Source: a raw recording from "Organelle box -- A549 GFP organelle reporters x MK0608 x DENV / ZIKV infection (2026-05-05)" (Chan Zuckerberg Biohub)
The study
Live human A549 lung adenocarcinoma cells carrying one GFP organelle marker and one mCherry virus reporter are filmed with or without dengue or Zika virus, and with MK-0608 (an inhibitor of viral genome replication) or its solvent DMSO. The collection allows organelles and reporters to be compared across these conditions.

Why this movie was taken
It is one of 16 fields of the uninfected, DMSO vehicle control. Fields of one well may overlap and are not independent replicates. Top left: GFP-SEC61B, an endoplasmic reticulum marker (maximum projection, possibly not the cells' whole depth). Top right: label-free phase, one plane. Bottom left: mCherry pAL40, a DENV infection sensor; from general knowledge, such sensors are ER-anchored and move into the nucleus when cut by viral protease. Bottom right: merge, GFP green, mCherry magenta. Spinning-disk confocal, 0.353 µm per pixel, fixed contrast, fluorescence at gamma 0.7; the brightest parts can saturate. Only 4 frames, 0, 6, 12 and 18 h after the first; cells can move, divide or detach unseen between them. No bleaching, drift or focus correction. It was not chosen for any event.

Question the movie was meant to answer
Without virus or antiviral, how do the cells, the ER marker and the sensor look, and does anything change over 18 h?

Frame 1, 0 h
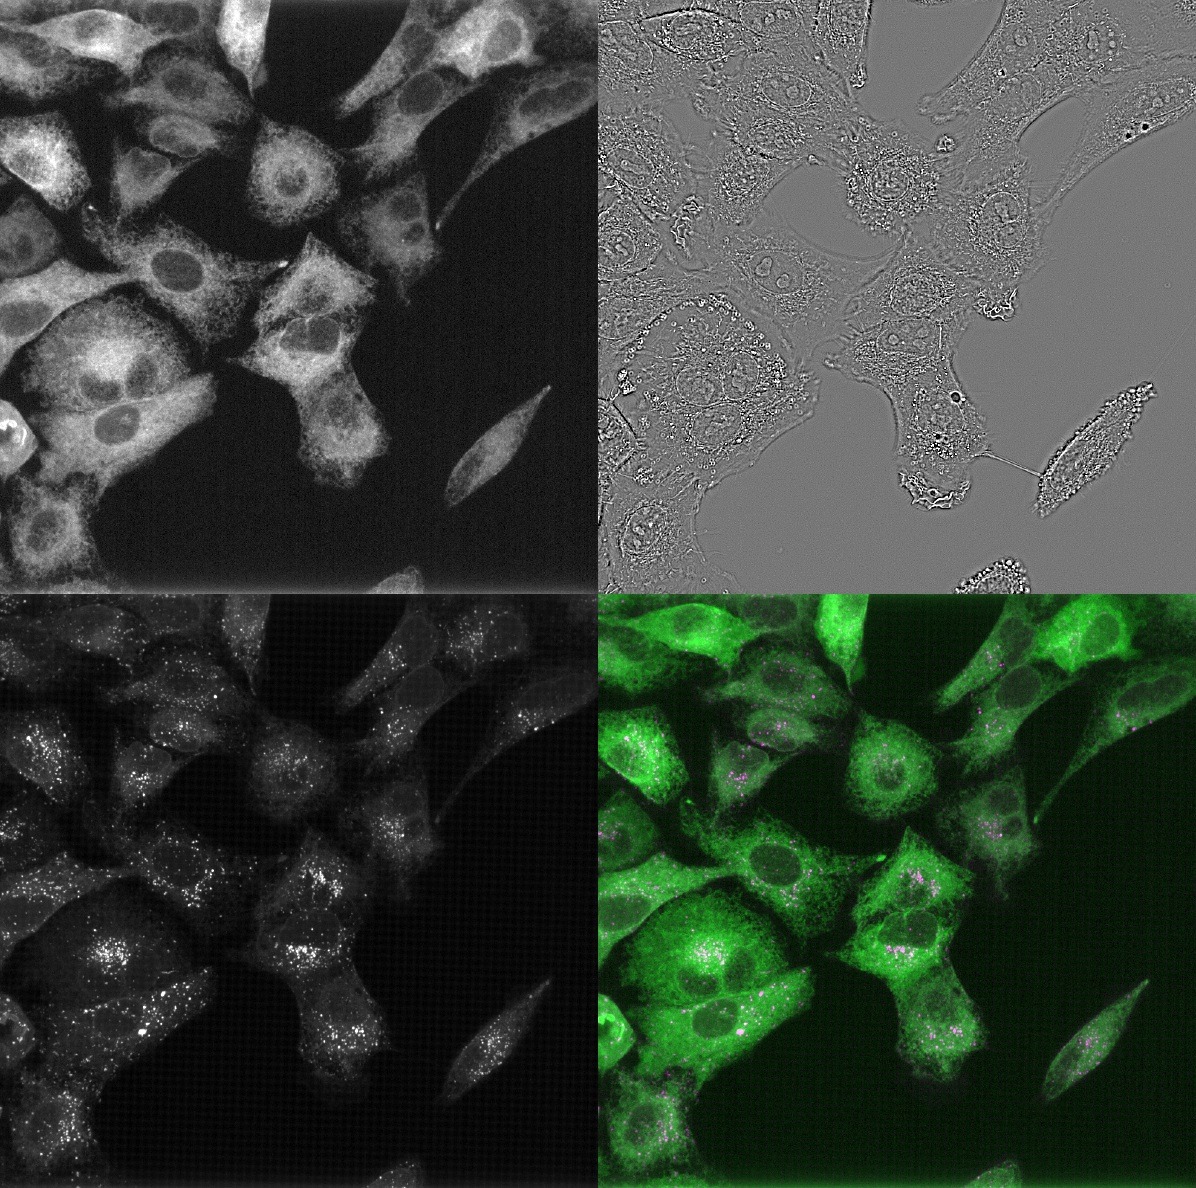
These A549 cells, a lung adenocarcinoma line of alveolar epithelial origin, are growing as a loose, uninfected sheet with open substrate to spread into. SEC61B is part of the channel that passes new proteins into the ER, so its GFP tag traces that membrane: dense around the nucleus, where the cell is thick, and thinning to a lacy network toward the edges, with nuclei left dark. Cells differ in SEC61B brightness, probably through expression level and thickness.

Flaviviruses replicate on ER membranes, and their protease would be expected to cut the sensor and send mCherry into the nucleus. Here, with only DMSO, the cells set the baseline for both reporters. Nuclei are indeed darker than the cytoplasm in the sensor channel, consistent with uncut sensor. Yet besides a faint cytoplasmic haze, the sensor gathers in bright puncta, often beside the nucleus. These are probably lysosomes or autophagic bodies, since mCherry resists acid and degradation, though aggregates are possible; without virus, puncta cannot be read as infection.

The cells look healthy: most are flat, with clear nucleoli and ruffled margins, and a thin strand links a spindle-shaped cell to its neighbour. One large cell appears to have two nuclei, suggesting failed cytokinesis or fusion.

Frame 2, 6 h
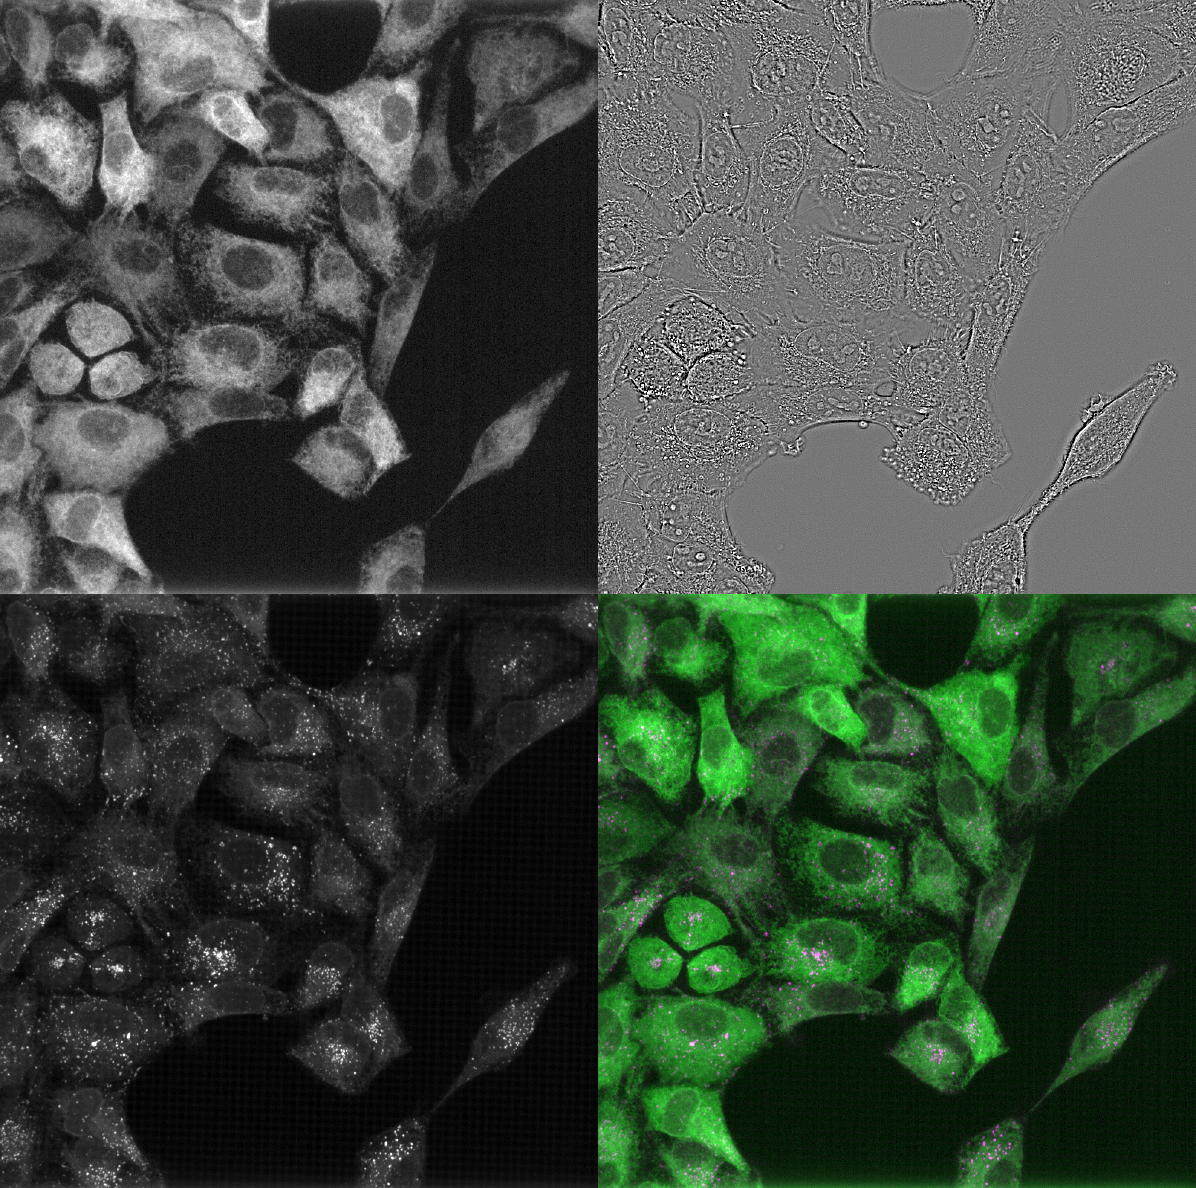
The sheet is closing its internal gaps as cells spread and crawl, and cells now cover about 73% of the field, up from about 64% at 0 h. More cells share it, although at six-hour spacing division cannot be separated from migration into view. Along the open substrate the margin has become smoother and partly concave, probably because actomyosin pulls it taut between adhesions.

Where the large, apparently binucleate cell sat, three compact bodies of similar size now meet at a common point. A tripolar mitosis caught after furrowing is a good explanation: a cell with doubled DNA often carries extra centrosomes, which can build a three-poled spindle. In other epithelial lines, binucleate cells have been filmed dividing into three (PMC5355243). Clear interphase nuclei are hard to see in them, which would suit compact cells fresh from mitosis. Whether the furrows have sealed cannot be told; the division went unseen, so neighbours gathering there remains possible. All three contain sensor puncta, as expected if vesicles were shared out at division.

The spindle-shaped cell has lost its strand to the sheet and is now joined by a long process to another cell, which has moved further into view. Sensor puncta persist while interphase nuclei stay darker than the cytoplasm around them, so there is still no sign of cleavage.

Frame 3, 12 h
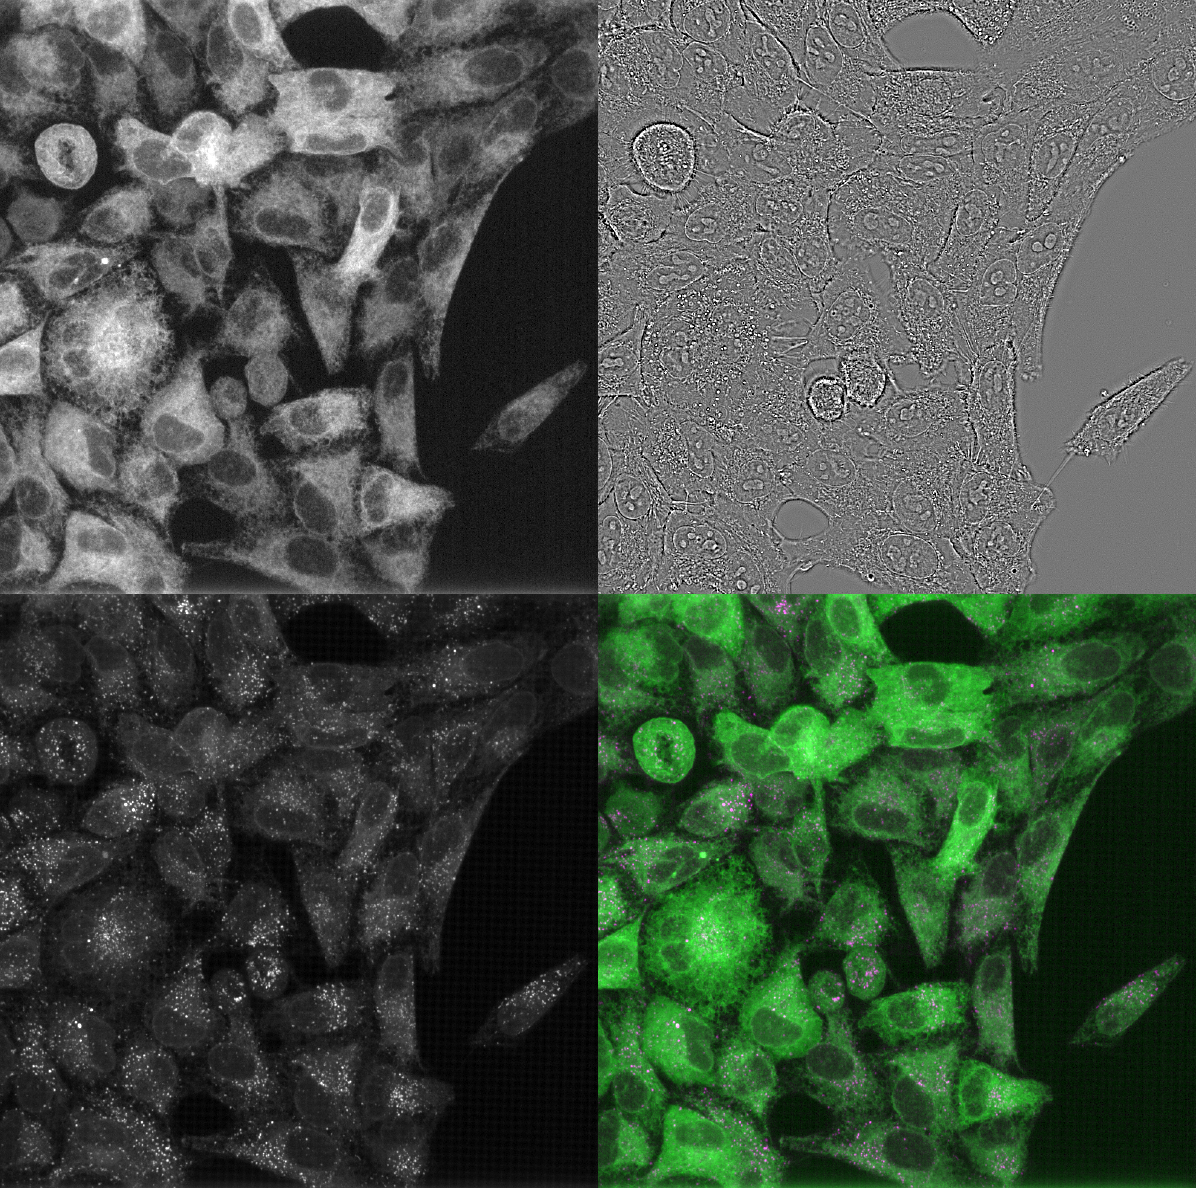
The sheet keeps spreading, now over about 84% of the field, and the large bay in its margin has shrunk to a small hole and a remnant at the edge of view. Mitosis is now directly visible: one rounded cell has its SEC61B-labelled ER and sensor puncta surrounding a dark centre, as expected in prometaphase or metaphase, when the spindle occupies a membrane-poor exclusion zone (PMC9066052). Two small rounded neighbours deeper in the sheet touch each other and could be newly separated daughters. They differ clearly in size, so an unequal division or cells rounding for another reason remains possible.

At the site of the three compact bodies lies one very large, flat cell with at least two nuclei and sensor puncta gathered centrally. Its footprint, about 1,700 µm², is close to that of the binucleate cell at 0 h (about 1,600 µm²). The simplest account is an incomplete three-way division: the furrows probably regressed and the lobes merged back into one multinucleate cell, an outcome filmed in other epithelial lines (PMC5355243). Fusion of separate cells or replacement by another large cell cannot be excluded, as the merger went unseen.

The spindle-shaped cell has pulled in its long process, leaving a thin tether to the sheet. Interphase nuclei remain darker than nearby cytoplasm in the sensor channel, so nothing suggests cleavage.

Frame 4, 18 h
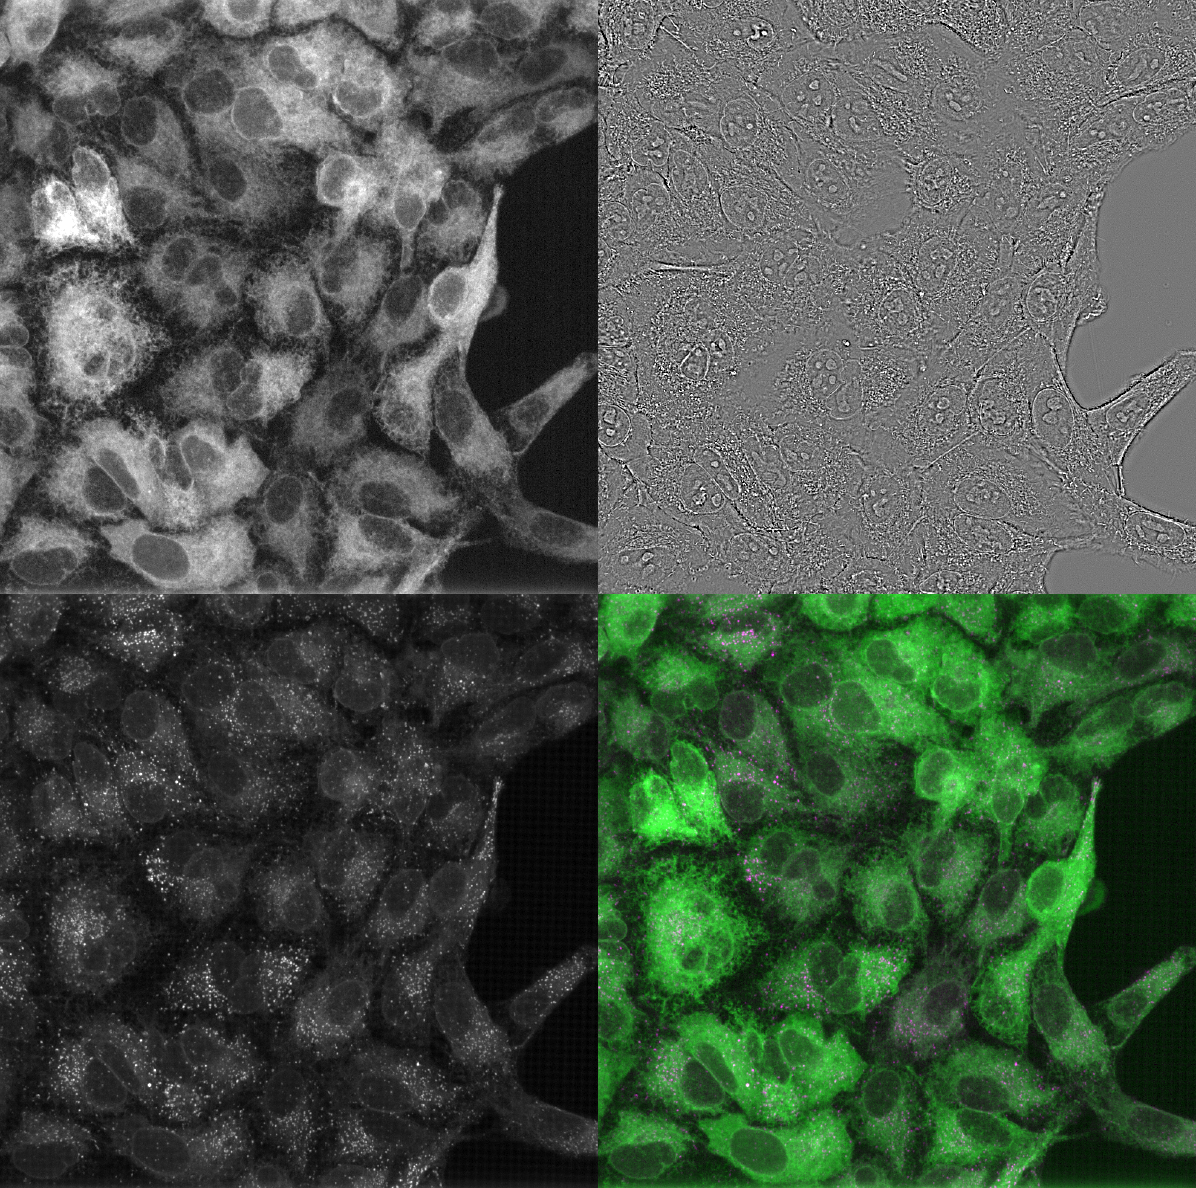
The uninfected sheet keeps filling in: the two internal gaps have closed as cells spread into them, cells cover about 92% of the field, and marginal cells stretch along the open substrate and reach outward. The spindle-shaped cell appears to have rejoined them, with a broad contact in place of its tether.

The dividing cell may have completed mitosis. Near its former position lie two adjacent cells with similarly strong SEC61B signal, as expected of daughters sharing one ER. Both are brighter than the mother's ER was, however, so they may instead have moved in. Where the small rounded pair sat, two nuclei press together between two puncta-rich cytoplasms, consistent with daughters re-flattening. No obvious rounded mitotic cell remains, though four snapshots cannot give a division rate.

The giant cell persists at a similar size, its nuclei clustered amid dense ER with a lacy fringe. This strengthens the multinucleate reading, but not a particular origin.

The sensor's brightest puncta have thinned out, from about 7 to 5 per 1,000 µm² of cells since 12 h, while its cytoplasmic haze holds steady. Sensor probably turns over in the puncta, or division dilutes them. Faint nuclear rims are consistent with some sensor remaining in ER membrane, and nuclei stay at about three-quarters of the nearby cytoplasmic level. Crowding and shape change, but nothing suggests viral cleavage.

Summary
These uninfected A549 cells behave as a growing epithelial sheet: they divide, crawl and spread into open substrate while keeping a reticular ER. Cover rises steadily, from about 64% of the field at 0 h to 73%, 84% and 92%, and visible cells roughly double, from about 26 to about 50, by division, migration into view or both. At 0 h the sheet is loose, with SEC61B dense around nuclei and lacy toward cell edges. By 6 h the internal gaps have shrunk, while a large bay remains under a smooth, concave margin, probably under actomyosin tension. At 12 h the bay is nearly filled, and one rounded cell has its ER around a dark centre, as in mitosis. By 18 h two strongly SEC61B-positive cells near that site may be its daughters, and the two remaining internal gaps have closed. A large, apparently binucleate cell (0 h) is followed at its site by three compact bodies (6 h), then a giant multinucleate cell (12 and 18 h). An isolated spindle-shaped cell makes and loses thin links to neighbours before broadly contacting the sheet at 18 h. The sensor stays in cytoplasmic puncta and haze, but its brightest puncta become scarcer.

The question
The movie answers this partly. All four frames show mostly well-attached cells, reticular or perinuclear SEC61B, and sensor that is punctate in the cytoplasm and lower in interphase nuclei (about 0.7 to 0.8 of nearby cytoplasm, without a rise), so there is no sign of viral cleavage. The main change is crowding. The sensor changes too: its brightest puncta fall from about 9 to 5 per 1,000 µm² of cells while the haze rises by about half. Bright puncta also became scarcer in all five other uninfected fields examined, three from this well and two given MK-0608, so the trend is not peculiar to this field. The puncta also look more evenly spread here, but that was not reproduced elsewhere. Image sharpness is stable, which argues against focus; simple bleaching should also have dimmed the haze, unless new sensor replaced it. SEC61B brightness varies widely between cells, but its average within cells stays nearly constant. One field at six-hour spacing cannot give division or death rates, and DMSO's own effect needs an untreated control.

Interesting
1. The binucleate cell, three compact bodies and giant cell may be one lineage: a tripolar division whose furrows regressed. The giant cell has nearly the footprint of the original (about 1,700 and 1,600 µm²), and incomplete multipolar mitoses of this kind have been filmed in other epithelial lines (PMC5355243). I am moderately confident that the final cell is multinucleate, but unsure of its origin. Imaging every five minutes with labelled histone, centrosomes and membrane would separate failed cytokinesis from fusion or replacement.

2. Sensor puncta without virus suggest that some sensor leaves the ER for lysosomes or autophagic bodies, where mCherry is known to keep its fluorescence (PMC3931630). Their loss of brightness could mean turnover, dilution by division, or bleaching of old sensor while new sensor is made. The puncta and their dimming are clear; their identity and the cause are guesses. LysoTracker or LAMP1 co-labelling, autophagy-deficient cells and a light-dose series would test this.

3. The spindle-shaped cell's strands may be retraction fibres, leftover division bridges or exploratory protrusions that help it rejoin the sheet. I am confident of the changing contacts, not of their nature. Frequent imaging with actin, tubulin and midbody markers, then cutting a strand by laser, would show what it is and whether it carries tension.

